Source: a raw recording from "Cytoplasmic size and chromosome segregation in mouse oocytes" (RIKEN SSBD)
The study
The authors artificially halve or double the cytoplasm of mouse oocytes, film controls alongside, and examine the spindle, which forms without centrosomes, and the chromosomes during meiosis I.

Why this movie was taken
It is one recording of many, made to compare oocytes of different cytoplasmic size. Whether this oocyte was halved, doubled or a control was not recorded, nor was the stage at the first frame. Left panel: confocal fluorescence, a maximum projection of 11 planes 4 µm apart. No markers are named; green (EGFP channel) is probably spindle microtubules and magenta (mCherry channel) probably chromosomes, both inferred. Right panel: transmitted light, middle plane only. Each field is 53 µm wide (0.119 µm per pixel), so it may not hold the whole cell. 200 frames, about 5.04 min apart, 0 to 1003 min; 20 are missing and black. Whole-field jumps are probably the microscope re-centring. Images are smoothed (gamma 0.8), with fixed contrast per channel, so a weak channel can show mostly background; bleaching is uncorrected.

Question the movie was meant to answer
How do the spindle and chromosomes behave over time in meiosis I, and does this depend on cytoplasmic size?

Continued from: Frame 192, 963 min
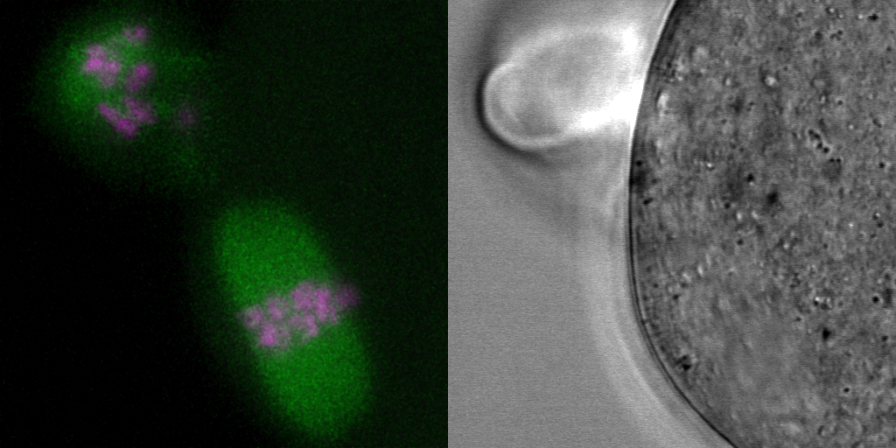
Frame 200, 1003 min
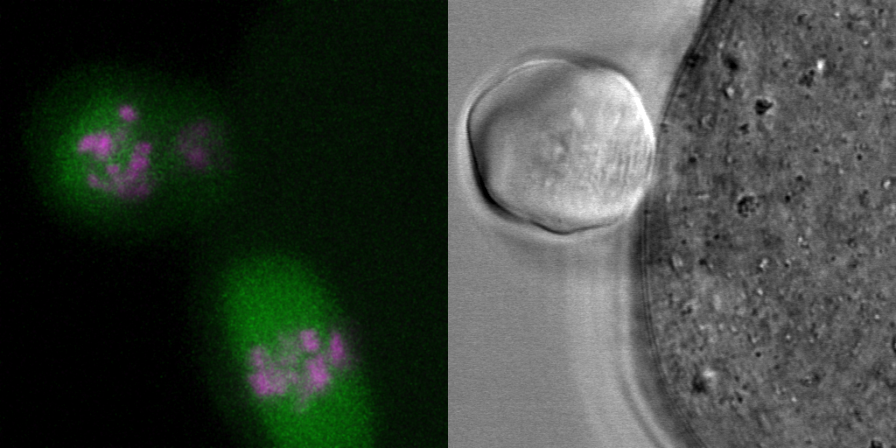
The oocyte ends the recording still holding metaphase II, about 410 min after its spindle took shape, and its dyads show no lasting separation. The probable microtubule barrel is still about 29 µm long at 988–998 min, before one end leaves the field. The plate loosens into distinguishable bodies and has an open centre by 1003 min, most simply a renewed tilt, though slight loss of alignment cannot be excluded. Emi2-dependent arrest awaiting fertilisation remains the likely explanation.

The polar body comes repeatedly into focus as a rounded, slightly angular cell about 22 by 21 µm, so the division was strongly unequal. Its chromosomes lie in a main cluster within the denser microtubule signal and a smaller group about 9 µm nearer the oocyte. That group sharpens and fades with viewing depth without steadily moving away, so it probably reflects scattered chromosomes rather than anaphase. No nucleus or plate has formed.

The wide cytoplasm at the start argues against a halved oocyte, but one cell of unrecorded class cannot show whether cytoplasmic volume shaped these events.

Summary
The oocyte begins in prophase I with an intact nucleus (0 min), which breaks down between 35 and 40 min as the chromosomes condense, probably under rising CDK1 activity. Probable microtubules then accumulate around the chromosomes, lengthen by 106 min, round up and lengthen again by 302 min, though turning of the spindle explains part of this. Kinetochore pulling probably stretches the bivalents, which stay staggered to 408 min and draw into a tighter band from 413 min. Homologues have separated by 449 min and lie about 33 µm apart by 469 min, probably after APC/C activates separase. The cortex bulges over both sets (454 min); a furrow between the bulges squeezes the central spindle to a thin bridge by 534 min, and one bulge becomes the polar body. The oocyte keeps its chromosomes condensed, dismantles its half of the anaphase spindle, and builds a probable meiosis II spindle by 590 min. It holds an apparent metaphase II arrest to 1003 min, while the polar body's chromosomes stay condensed and disordered.

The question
The movie answers partly. It clearly shows one course of meiosis I: nuclear breakdown to homologue separation takes about 6.8 hours, with slow alignment, broad spindle ends and no clear pole-first migration, only a slight broadside approach to the cortex (about 8 µm away at 106 min, 3–5 µm before anaphase). The last clearly displaced bivalent (423 min) precedes anaphase by only 21–26 min. No laggard remains visible at 469 min, and the roughly 20 dyads at 756 min fit balanced segregation, though overlap prevents a firm count. It does not answer whether cytoplasmic size matters, because this oocyte's class is unrecorded and no other size is compared. Cytoplasm fills the whole field at 0 min, implying a section at least about 75 µm across if round; this argues against a halved oocyte (normal 70–80 µm, PMC4728387) but cannot separate control from doubled. Marker identities remain inferred, and spindle tilt limits length measurements.

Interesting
1. The polar body gathers a microtubule-rich mass around its condensed chromosomes (625–791 min) but forms no clear plate or nucleus. It may keep some CDK1 activity without enough organising factors. Polar bodies in two other recordings of this set also hold microtubule signal around condensed chromosomes, so this is not peculiar to this cell. I am confident of the condensation, but less so of a real spindle. Tubulin and pole-protein staining with a CDK1 sensor would test this.

2. The oocyte divides a spindle lying along the cortex, raising two bulges, one near each chromosome set (454 min). One becomes the polar body as the spindle axis swings about 45° into it (469–534 min), and the other relaxes. This resembles anaphase II; most meiosis I spindles in other work stand perpendicular to the cortex (PMC6168559). The polar body ends about 22 µm across, like those in two other recordings, so the side-on start cost little asymmetry. The bulges are clear; that chromatin induces them, and that the spindle rather than the whole cell turns, are guesses. Live F-actin imaging of the whole cell in 3D, with actin-based migration blocked, would test this.

3. The oocyte loses its half of the anaphase spindle while the polar body keeps a microtubule cone (544–554 min); the polar body's chromosomes also loosen later. CDK1 may recover at different times on the two sides. The timing difference is fairly secure, the cause a guess. A CDK1 sensor and photobleaching across the neck would show whether their cytoplasms differ and still exchange.

